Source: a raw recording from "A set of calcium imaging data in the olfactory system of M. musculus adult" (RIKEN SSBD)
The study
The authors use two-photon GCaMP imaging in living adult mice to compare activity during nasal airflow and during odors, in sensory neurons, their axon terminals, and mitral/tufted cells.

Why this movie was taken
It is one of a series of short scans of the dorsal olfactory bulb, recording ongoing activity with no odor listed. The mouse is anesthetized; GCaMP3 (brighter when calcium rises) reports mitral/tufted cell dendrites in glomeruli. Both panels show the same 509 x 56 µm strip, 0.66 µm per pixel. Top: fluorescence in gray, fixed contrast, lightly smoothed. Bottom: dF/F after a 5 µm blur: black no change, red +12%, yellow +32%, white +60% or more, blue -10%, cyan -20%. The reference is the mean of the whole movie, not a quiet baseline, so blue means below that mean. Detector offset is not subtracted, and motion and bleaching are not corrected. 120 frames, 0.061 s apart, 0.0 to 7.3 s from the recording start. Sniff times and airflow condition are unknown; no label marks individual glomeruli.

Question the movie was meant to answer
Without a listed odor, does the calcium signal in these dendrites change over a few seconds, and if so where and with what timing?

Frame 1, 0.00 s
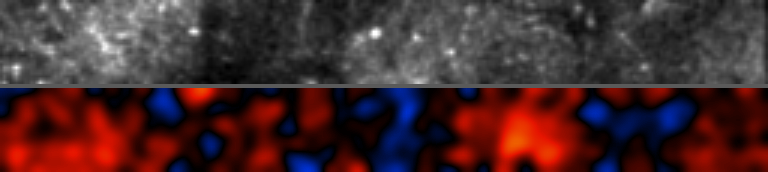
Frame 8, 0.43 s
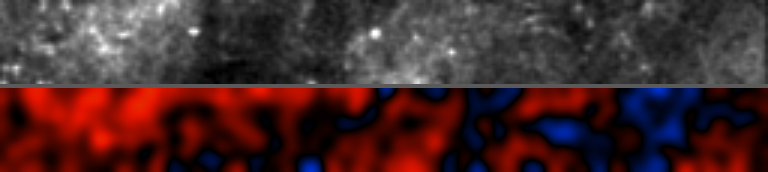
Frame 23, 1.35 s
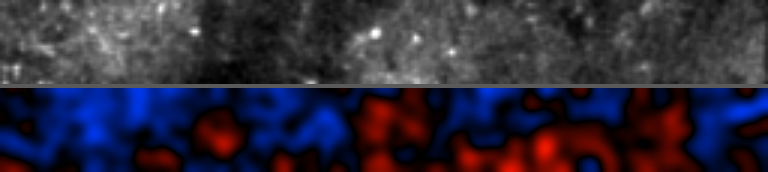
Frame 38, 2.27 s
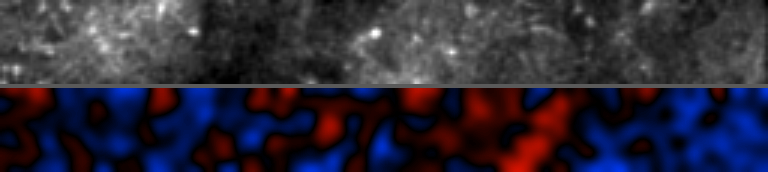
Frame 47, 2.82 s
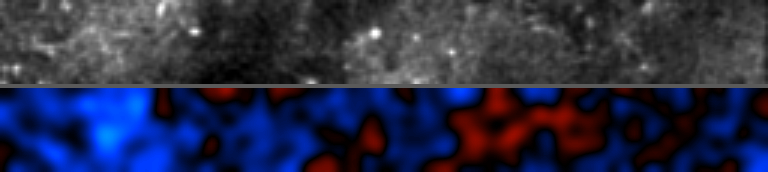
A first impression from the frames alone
One glomerulus-sized patch cycles at about 2.76 Hz without a listed odor, and other tufts do not share the rhythm strongly. Seen: the patch alternates above and below its mean about every 0.36 s for the whole recording. It is low at 1.35, 2.09, 2.45, 2.82, 4.97 and 6.44 s, and high at 0.37, 3.74, 4.78, 6.63 and 7.30 s. The central and far-end tufts often move differently. Known: anesthetized rodents breathe at 2-4 Hz, and many tufted cells lock to sniffing without odor. Inference: this glomerulus may be airflow-sensitive and its neighbours much less so, which would be a per-glomerulus difference in background drive that odor signals must rise above. Local axial movement with breathing is the main rival.

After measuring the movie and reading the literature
Breathing-rate calcium rhythm, strong in some patches only
With no listed odor, one end of this strip of mouse olfactory bulb brightens and dims about 2.8 times a second, a usual breathing rate for anesthetized mice, while other patches do so weakly or not measurably; breath-paced activity that differs between patches has already been published.

What would decide the cause, a breathing trace, a red channel or controlled airflow, is not in this dataset. What follows separates what is seen from what is inferred.

In an anesthetized mouse each breath draws air over sensory neurons, and their target cells are often paced by it. This half-millimetre strip shows such a rhythm, unevenly distributed. The first reader saw correctly: the bright left patch rises and falls every 0.36 s throughout, with 70% of its power at 2.5-3.0 Hz, an amplitude of 6.6% and stable phase. All 11 cited frames have the stated sign, and none of 9,000 noise surrogates matched the peak.

Two details change. The rhythm is not confined to one patch: the dim area beside it follows in phase, and 11 of 16 windows along the strip carry some of it, 6 strongly. Two middle tufts follow at about 2%, peaking slightly earlier; the far right does not measurably.

All three other strips show it too, at 2.77-2.83 Hz, strongly in 22 of 64 windows over the four movies and not in 22. One was scanned at another frame interval, which argues against a sampling artefact.

Movement is the serious rival. Lateral movement is too small in the main strip: a simulated shift larger than any measured there changes the patch by 0.2% at most. Movement in depth was not measured. Against it, four areas in one other strip show three phases, differing by 42-114 degrees in 5 of 6 pairs. But the main strip is almost one-phase, and bright spots do not settle it: of 102 in rhythmic surroundings, 47 follow, 45 cannot be resolved and only 10 are demonstrably steady. Removing estimated motion also lowers the patch from 6.6 to 5.2%. I put depth movement at about 15%.

The best reading remains breath-paced calcium in mitral/tufted dendrites, strong in some areas and weak in others. That 2.8 Hz is breathing is inferred from usual rates. That nasal airflow, rather than ambient odor or central drive, causes it is untested, as is whether strength reflects receptor type or merely focus and baseline.

The kind of result is known. PMC7073388 reports a 2-4 Hz respiration-locked peak before odor in glomeruli, including mitral/tufted ones, with strength differing between glomeruli; PMC7378796 shows sniff-locking without odor. The likely source, Iwata 2017, could not be read; others describe it as reporting airflow responses in a large share of glomeruli. Nothing clearly new remains beyond this further example.

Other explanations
1. Movement in depth with breathing (about 15% as main cause). For: weak lateral motion and sharpness at 2.8 Hz; 47 of 102 bright spots follow, often more strongly than surroundings, as small structures moving through focus or active dendrites would. Against: 10 of 102 spots are steady though a rhythm was detectable; several phases at once in no. 63. Not measured directly.

2. Lateral movement (about 1%). Largest main-strip windowed estimate is 0.073 raw pixel; simulation at 0.1 gives at most 0.2% in the patch. Not simulated in the other movies; regression-based predictions there were seen only in part because the output was cut.

3. Scan, laser or sampling artefact (under 1%). Frequency is constant in Hz at two frame intervals; quiet areas share the same frames.

4. Noise (under 1%). Surrogates.

5. Ambient odor in each breath instead of mechanical airflow (about 25%). Predicts the same movie.

6. Intrinsic tufted-cell bursting or central respiratory drive (about 10%). Not separable without breathing and airflow control.

7. Depth, baseline or detector offset, rather than receptor type, contributes to the amplitude differences (about 40%). The dim area may be out-of-focus parts of the patch's own glomerulus.

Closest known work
PMC7073388 (opened), nearest: in anesthetized mice, glomerular calcium (GCaMP3 signals; including Pcdh21-Cre mitral/tufted neurons) has a 2-4 Hz respiration-locked peak before odor, larger in medial than lateral glomeruli of the same receptor, in postsynaptic cells but not in OSN terminals. Same: no-odor rhythm, same band, strength differing between glomeruli. Different: wide-field camera, breathing recorded, named TAAR glomeruli. Left as new: only this unlabelled strip as a further example.

PMC7378796 (opened): two-photon GCaMP6f with nasal-flow recording; OSN glomeruli and tufted and mitral cells lock to sniffs without odor. Different: cell bodies or OSN terminals, faster indicator.

PMC13116878 (opened): glomerulus-specific basal activity map in awake mice, partly airflow-driven, suppressed by anesthesia. Different: mean level, not a per-breath rhythm.

PMC6597857 (opened): clean-air inhalation responses in 22 of 231 superficial tufted cells and 0 of 89 mitral cells. Different: artificial inhalation at 0.25 Hz.

PMC3610170 (not opened; abstract only): M/T activity predicted by sniff timing.

Iwata 2017 Neuron: not available.

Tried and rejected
- Duplicate frames and saturation: none found.
- Lateral motion as cause: global, windowed and simulated; too small in the main strip.
- Four steady bright spots as proof against depth movement: withdrawn after counting all 102.
- Motion as a breathing clock: rejected; its phase varied between movies (78, 113, -175, -91 degrees), the largest peak was at 3.8-3.9 Hz in two of four (nos. 63 and 54), and brightness changes can contaminate it.
- One isolated patch: rejected.
- 'Others do not share it' in the strict sense: rejected for x118-188.
- A claim that all four spectra show slow events: withdrawn; three of four.
- Display processing as the source: the AVI is compressed and lightly smoothed, with gamma (inverted here) and fixed contrast; the dF/F panel adds a 5 µm blur and a whole-movie mean reference. None of these can create a 2.8 Hz rhythm in some areas of the same frames, but the unknown offset makes percentages across dim and bright areas uncertain. No projection or temporal averaging was used; all 120 frames were analysed.
- First version of one script failed at the 7.30 s index; redone by frame number in a check.

